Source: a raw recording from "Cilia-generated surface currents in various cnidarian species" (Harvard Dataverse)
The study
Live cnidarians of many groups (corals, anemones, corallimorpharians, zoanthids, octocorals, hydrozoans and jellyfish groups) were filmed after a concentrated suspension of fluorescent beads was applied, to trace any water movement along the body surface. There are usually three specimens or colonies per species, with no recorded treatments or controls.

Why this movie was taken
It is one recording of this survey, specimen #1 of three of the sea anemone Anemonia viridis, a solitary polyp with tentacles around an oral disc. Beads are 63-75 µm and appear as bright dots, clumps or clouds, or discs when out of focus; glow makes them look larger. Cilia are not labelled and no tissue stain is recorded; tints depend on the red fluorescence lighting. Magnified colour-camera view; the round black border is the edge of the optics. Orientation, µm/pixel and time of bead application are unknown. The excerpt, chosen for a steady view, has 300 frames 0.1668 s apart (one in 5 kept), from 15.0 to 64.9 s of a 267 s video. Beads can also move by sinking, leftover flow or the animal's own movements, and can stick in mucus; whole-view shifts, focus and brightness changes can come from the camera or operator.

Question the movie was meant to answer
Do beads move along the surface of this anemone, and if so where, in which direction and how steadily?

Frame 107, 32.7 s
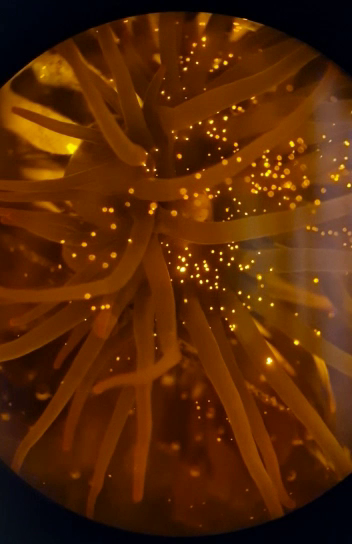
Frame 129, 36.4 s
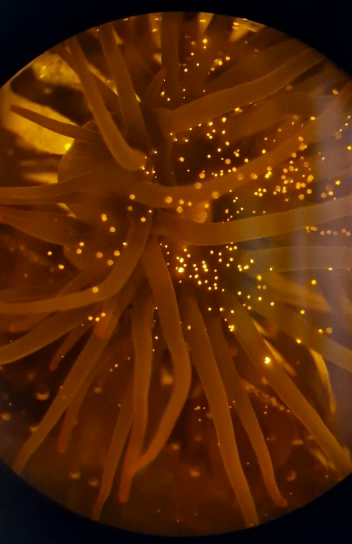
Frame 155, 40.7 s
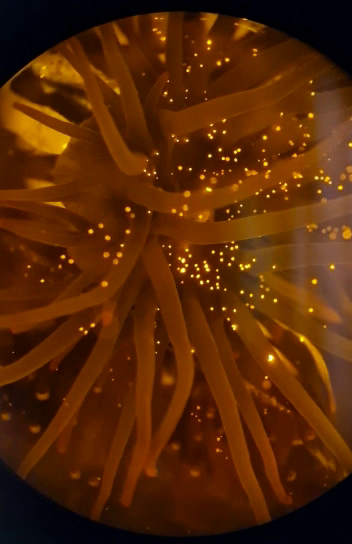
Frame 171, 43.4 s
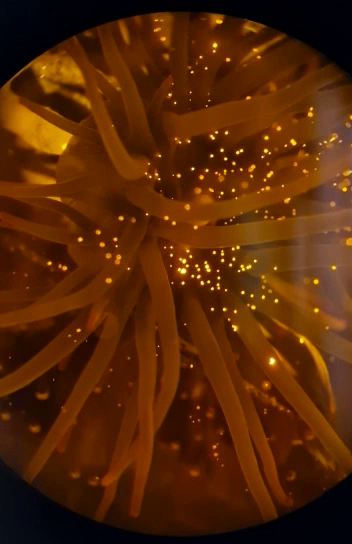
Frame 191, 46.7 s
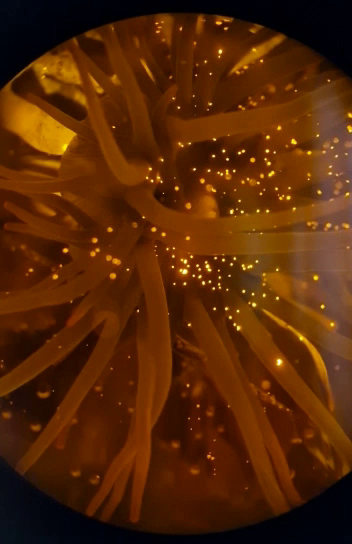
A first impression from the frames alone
Current above the crown reverses on one side, then strengthens outward after the first stream has died away. Beads first cross the centre together, slow, and stall or split near 28-32 s. They then move outward on opposite sides, and on the side away from the dense cluster they speed up until about 60 s. A leftover current that is only running down should not recover. Inferred candidates are ciliary pumping off the disc, water displaced by slow change in body shape, a large eddy, or a sinking bead-laden plume that spreads over the crown. The frames do not choose between them.

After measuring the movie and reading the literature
Water above anemone reverses, then speeds up again
Beads drifting above a sea anemone's tentacles slowed almost to a stop, then turned and sped up outward on one side, but without an empty-dish or stilled-cilia control this cannot be told apart from ordinary water movement in the dish.

The tests that would settle the cause cannot be run here: there is no empty dish, no dead or cilia-arrested polyp, and only part of the 267 s recording. What follows separates the motion, which is measured, from its cause, which is inferred.

The motion is real. On the left of this Anemonia viridis, beads first sweep up the image, calm by 27-35 s, then stream left, away from the dense cluster. Of 10 beads tracked from the calm into the later phase, 10 sped up leftward and 6 reversed their sideways direction. Mean leftward velocity peaks at 4.7 px/s at 57.5 s. The later fall is uncertain: 5 of 10 beads slowed. The right side moves right throughout and does not recover. Camera drift, splicing and bead turnover do not explain this. The view is a projection, however, so beads descending through sheared water could exaggerate the speed-up. The excerpt also omits delivery and the ending.

Moving beads pass over tentacles, while beads on tissue stay put. This is water above the crown rather than transport along the skin. Tentacle sweeping is a poor driver of the speed-up: tentacle activity stays low as the beads accelerate, with a correlation near zero after 27 s.

The evidence on direction is divided. In specimen 1 the late tracks point away from the disc, 30 of 36 and then 18 of 18. This goes against a simple one-way drift and fits either a disc-centred outflow or water descending and spreading. In specimen 3, a late flow also builds after a lull, but only 8 of 21 tracks right of the disc point outward and 18 of 21 run left, across the animal. Specimen 2 calms and then reverses from down to up the image, with no disc centre to test. So decay and re-strengthening appear in 3 of 3 specimens; two-sided outflow in 1 of 2 testable.

The nearest opened paper, the survey itself (PMC13111671), reports no surface-associated flow in Anemonia and says filming began once the water had settled. These excerpts agree on the surface but show water still moving above it. The reversal is not described in the passages I read.

I favour unsteady dish water (about 60%). Sinking, spreading water (15%) and ciliary pumping (12%) remain open. The reader's premise that leftover flow cannot recover is too strong, since a shifting eddy can do so locally. The practical lesson is that outward beads above a polyp do not by themselves show a ciliary current.

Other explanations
1. Bead-laden or cooler water sinking onto the crown and spreading (about 0.15). For: two-sided outward spread in specimen 1; 1.09 g/cm3 beads, about 0.16 mm/s by a Stokes estimate; some outward beads sharpen late (bead 153, FWHM 5.4 to 3.2 px). Against: bead 153 is still suspended after 48 s; sinking does not itself explain late acceleration.
2. Ciliary pumping off the disc (about 0.12). For: the same two-sided outflow, 18 of 18 late tracks. Against: settled beads do not stream; movers pass above tentacles; specimen 3 flow crosses the disc; the paper reports no surface flow in Anemonia. No cilia data.
3. Water pushed by tentacles or shape change (about 0.08). Tested: tentacle-motion activity in the left box falls from 3.1 to about 1.1 while bead speed rises from 2.5 to 4.9 px/s; from 27 s on, activity against bead speed rho -0.03, tentacle vx against bead vx rho 0.21, step changes rho 0.01. Over the whole excerpt vx rho is 0.45, so early motion may be linked. Slow whole-body shape change outside the box was not measured.
4. Tracking artefact or mixed heights giving false acceleration (about 0.05). Against: 10 of 10 individual beads accelerate. Bead descent through sheared water could still raise their speed without the water itself accelerating; fixed-place speeds also rise, but on only 1-9 beads per cell.

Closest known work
PMC13111671 (opened): same survey, genus and method. Same: no streaming along the Anemonia surface. Left as new: the timed reversal and speed-up of water above the crown, whose cause is untested.
Abstracts only, not opened: PMC7200650, ciliary vortices at coral tissue with arrested-cilia controls; PMC13319206, ciliary flow in black corals; PMC12377810, flow from pulsating soft corals. From their abstracts none describes a reversal above an anemone crown.

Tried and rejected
Background phase correlation disagreed between regions, so settled disc beads were the reference. Unfiltered tracks included tentacle edges and dim specks, so tracks were filtered by brightness and displacement. A first filter in specimens 2 and 3 admitted beads on swaying tentacles; straight-track filters reduce but may not remove them. Bead size as a height gauge was inconclusive. Tentacle sweeping as driver of the late speed-up was tested and not supported. My earlier reading that the flow was simply one-way drift was weakened by the specimen 1 direction counts. Searches in checks gave no direct match.

